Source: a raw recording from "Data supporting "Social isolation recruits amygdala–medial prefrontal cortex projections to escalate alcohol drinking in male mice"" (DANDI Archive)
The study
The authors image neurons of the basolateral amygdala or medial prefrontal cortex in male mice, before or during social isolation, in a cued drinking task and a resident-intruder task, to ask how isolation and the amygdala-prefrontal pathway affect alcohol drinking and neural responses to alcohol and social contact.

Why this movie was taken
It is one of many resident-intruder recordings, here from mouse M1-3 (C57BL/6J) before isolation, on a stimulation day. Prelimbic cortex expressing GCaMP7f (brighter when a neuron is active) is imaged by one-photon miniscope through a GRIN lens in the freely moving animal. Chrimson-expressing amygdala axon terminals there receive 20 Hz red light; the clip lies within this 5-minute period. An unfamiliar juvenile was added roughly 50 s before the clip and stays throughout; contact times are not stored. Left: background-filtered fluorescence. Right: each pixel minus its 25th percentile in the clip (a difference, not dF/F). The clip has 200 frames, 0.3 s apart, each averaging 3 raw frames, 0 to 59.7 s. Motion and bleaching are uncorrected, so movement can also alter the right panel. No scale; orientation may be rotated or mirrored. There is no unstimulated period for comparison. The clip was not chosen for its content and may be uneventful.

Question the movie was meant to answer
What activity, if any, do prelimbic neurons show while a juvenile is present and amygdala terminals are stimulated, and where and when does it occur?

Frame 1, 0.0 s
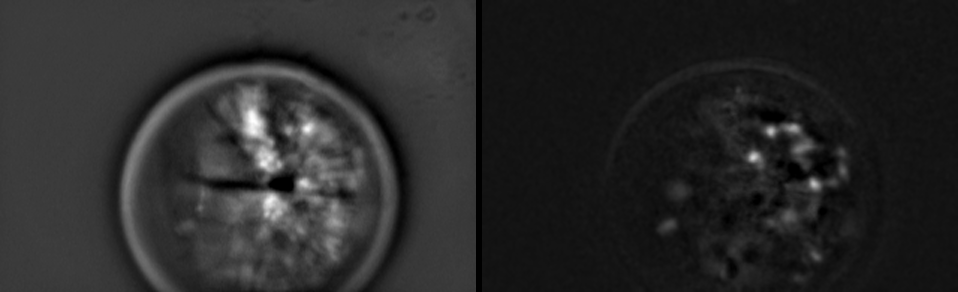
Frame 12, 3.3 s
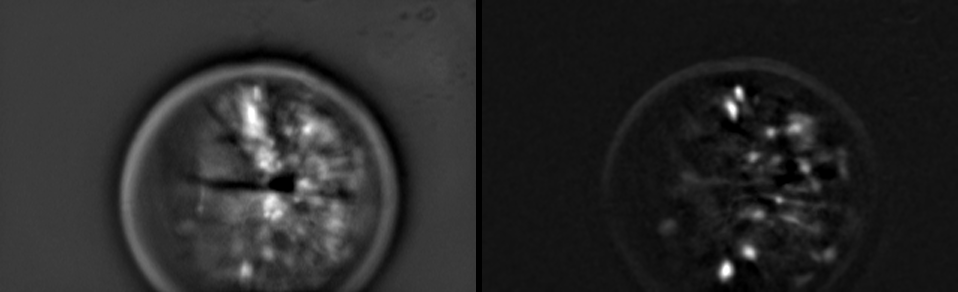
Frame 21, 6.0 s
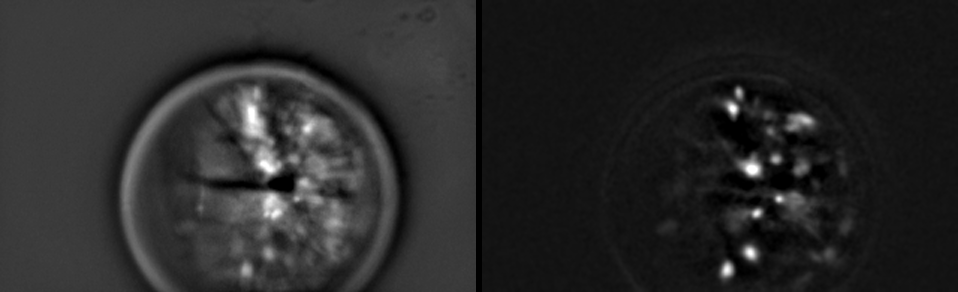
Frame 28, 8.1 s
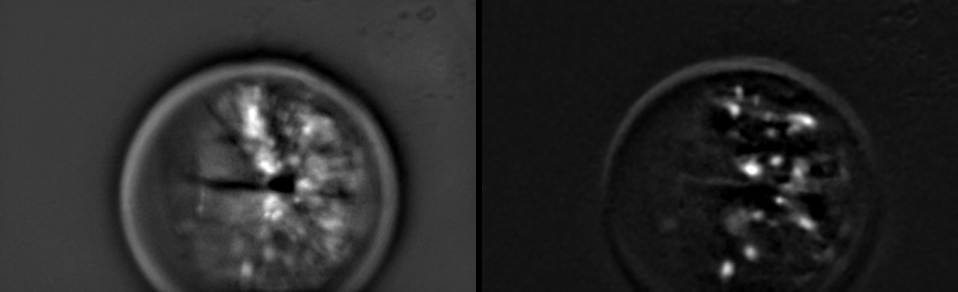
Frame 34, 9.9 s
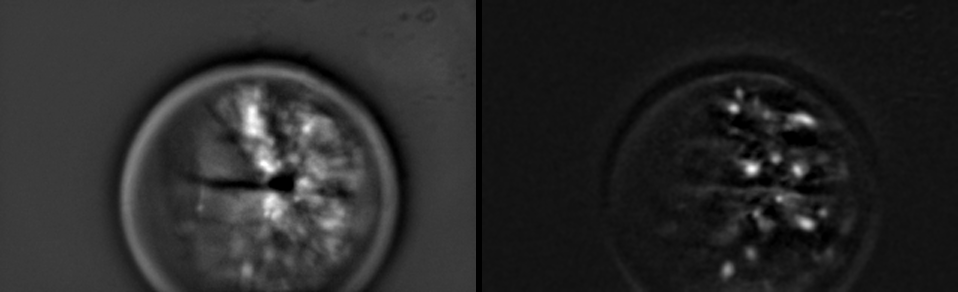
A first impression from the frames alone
Much of one set of active neurons seems to return about 45 s later. Seen: in the fixed close-up, sources active in the first 0-14 s reappear at nearly the same positions at 49-54 s. They are the field-edge neuron, its neighbour farther from the vessel (3.3 and 50.4 s), the compact cell recruited at 11.4 s (on again around 50 s), a small cell toward the side margin (about 11 and 50 s), and the central cell of 0-1.5 s (strong again at 53 s). Most are weak or absent through much of 18-48 s. The notes stress reuse of the field-edge neuron but not the return of several members together. Known: cortical ensembles can recur. Inference: a shared state, such as renewed contact or a local recurrent assembly, may recall this set. The cells were not tightly synchronous in the first episode, and brighter-expressing cells are easier to see twice.

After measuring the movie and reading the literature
Some cells fire twice; set return unproven
Five named prefrontal neurons that were active in the first 14 seconds do light up again at the same spots about 40-50 seconds later, but only 7 of 23 early cells do so, where about 6 are expected by chance, so the return of a whole set is not shown.

What cannot be tested comes first. Contact times are not stored, the light is on throughout, and only 60 s of the recording was available, so neither renewed contact, a recurrent assembly nor stimulation can be tied to what is seen. The question that can be tested is whether a group of prelimbic neurons came back as a group or whether several simply fired twice.

Re-firing is real for 5 of 5 named cells: the field-edge cell at 0.9 and 48.9 s, its neighbour at 2.1 and 49.5 s, a compact cell at 11.4 and from 45.9 s, a side-margin cell at 9.0 and 48.9 s, and the central cell at the clip start, 39 and 52.5 s. Simple traces without registration or filtering show the same. Footprints match closely for most, less well for the compact cell. The field-edge cell was also on at 16-24 s, and the central cell returned before the claimed episode.

The return of a set is not supported. Of 42 sources, 23 started in the first 14 s and 11 at 46-54 s; 7 did both, with 6.0 expected if identity is random (p=0.37). Restricting the comparison to cells that fire at least twice leaves no excess (p=0.38-0.54). Sixteen of 23 early cells do not start again, the early and late population patterns correlate at -0.14, and no moments 30 s or more apart resemble each other. None of five other movies shows excess overlap, though cells often fire again after 20 s in all five.

Several measurements lean the other way. A uniform null gave p=0.015. A swap shuffle gave 0.007-0.08, and onsets at 48.5-51 s are mostly early members (7 of 7, or 6 of 7; window-corrected p=0.06-0.39). Four or five cells are early, silent, then back, where about two are expected (p=0.03-0.25). The overlap test would miss a late set drawn 80% from early cells half the time. A small partial recall therefore remains possible, at about 15%.

Averaging and motion cannot have produced the re-firing, but the excerpt matters: one clip gives one early episode, cut at its start, and one late episode.

The most likely reading is ordinary repeat firing, with large chance overlap because the early window is generous. The nearest paper opened, PMC12218259, already reports that socially modulated prefrontal neurons are largely consistent across repeated juvenile encounters, with behavioural labels. The source paper describes bout-aligned and isolation-like ensembles and, in the passages read, no within-minute recurrence.

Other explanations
1) A small subset (3, 6, 13, 20, 31, perhaps 18 or 36) re-engaged together at 48.5-52 s by a shared state such as contact: about 20%. For: onsets drawn mostly from early cells; 4-5 of them below the vessel; silent-gap count above expectation. Against: threshold-dependent, weak after window correction, one clip; the number of onsets near 49 s is not exceptional (3 in 1.5 s; busiest window 6, null median 6). Cause untested.
2) Motion, focus, filtering or display artefact for the five named cells: about 3%. Against: compact matching footprints, sub-pixel shifts, sharpness 3.9-5.0 at sampled frames, decay fits 4.3-9.4 s, and the same signals without registration, band-pass or pixel baseline.
3) Different adjacent cells or crosstalk in the two episodes: about 4% for the set; more plausible for 13, 18, 20.
4) Expression bias: little; median peak of recurring vs early-only cells 42 vs 37.
5) Drive by the 20 Hz light: not separable here; repeat firing also occurs in 2 of 2 no-light movies, from other mice after isolation.

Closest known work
Nearest: PMC12218259 (opened, passages). mPFC microendoscope imaging in 8 mice meeting juveniles; the socially modulated neurons are largely consistent across epochs and contexts, tested against circular shuffles. Same: prefrontal cells re-used over repeated social epochs. Differs: behaviour-labelled, many epochs, no BLA stimulation. Left as new: only the unproven possibility of a partial return within a minute under stimulation.
PMC8118626 (opened, passages): prefrontal coactivity patterns carry social information; source of the swap shuffle idea. Differs: coactivity at about 100 ms, decoding, no 45 s return.
PMC8376248 (opened, passages): stable ensembles in visual cortex vs circular-shift surrogates. Differs: region, days to weeks.
PMC13633117 (source, opened, passages): same task, bout-aligned; no within-clip recurrence in the passages read.
PMC11224261 (search only, a check, not opened): reactivation of prelimbic encoding ensembles in fear conditioning.

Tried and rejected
Circular-shift null: no excess (overlap p=0.33-0.59; silent-gap count p=0.13-0.30), but discounted because rolling a 60 s clip with slow decays joins its end to its start and inflates long-lag similarity. Replaced by permutation of cell identity and swap shuffle. Uniform-event null (p=0.015) goes against my reading but ignores that the early window is richer in onsets (23 cells vs 15.6 under that null). Stratifying by side of the vessel: 6.0 expected, p=0.37. Replay order: rho 0.02. Best of 45 window pairs: p=0.087 uncorrected. Phase correlation reported <0.1 px but recovered injected shifts imperfectly (1.0 px read as 0.84), so a gradient fit was used. Positive control: pasting the early traces into the clip end gave p=9e-7. One run failed on a reshape. Cannot be run here: CNMF-E on the full 5 minutes, alignment to contacts, no-light session of this mouse. Excerpting: a 60 s clip gives one early and one late episode only, and the early one is cut at its start (cells already bright are counted as starting at 0 s). Averaging 3 raw frames blurs onset order below 0.3 s but cannot create a return. Band-pass shadows can lower neighbours and bias the population correlation.

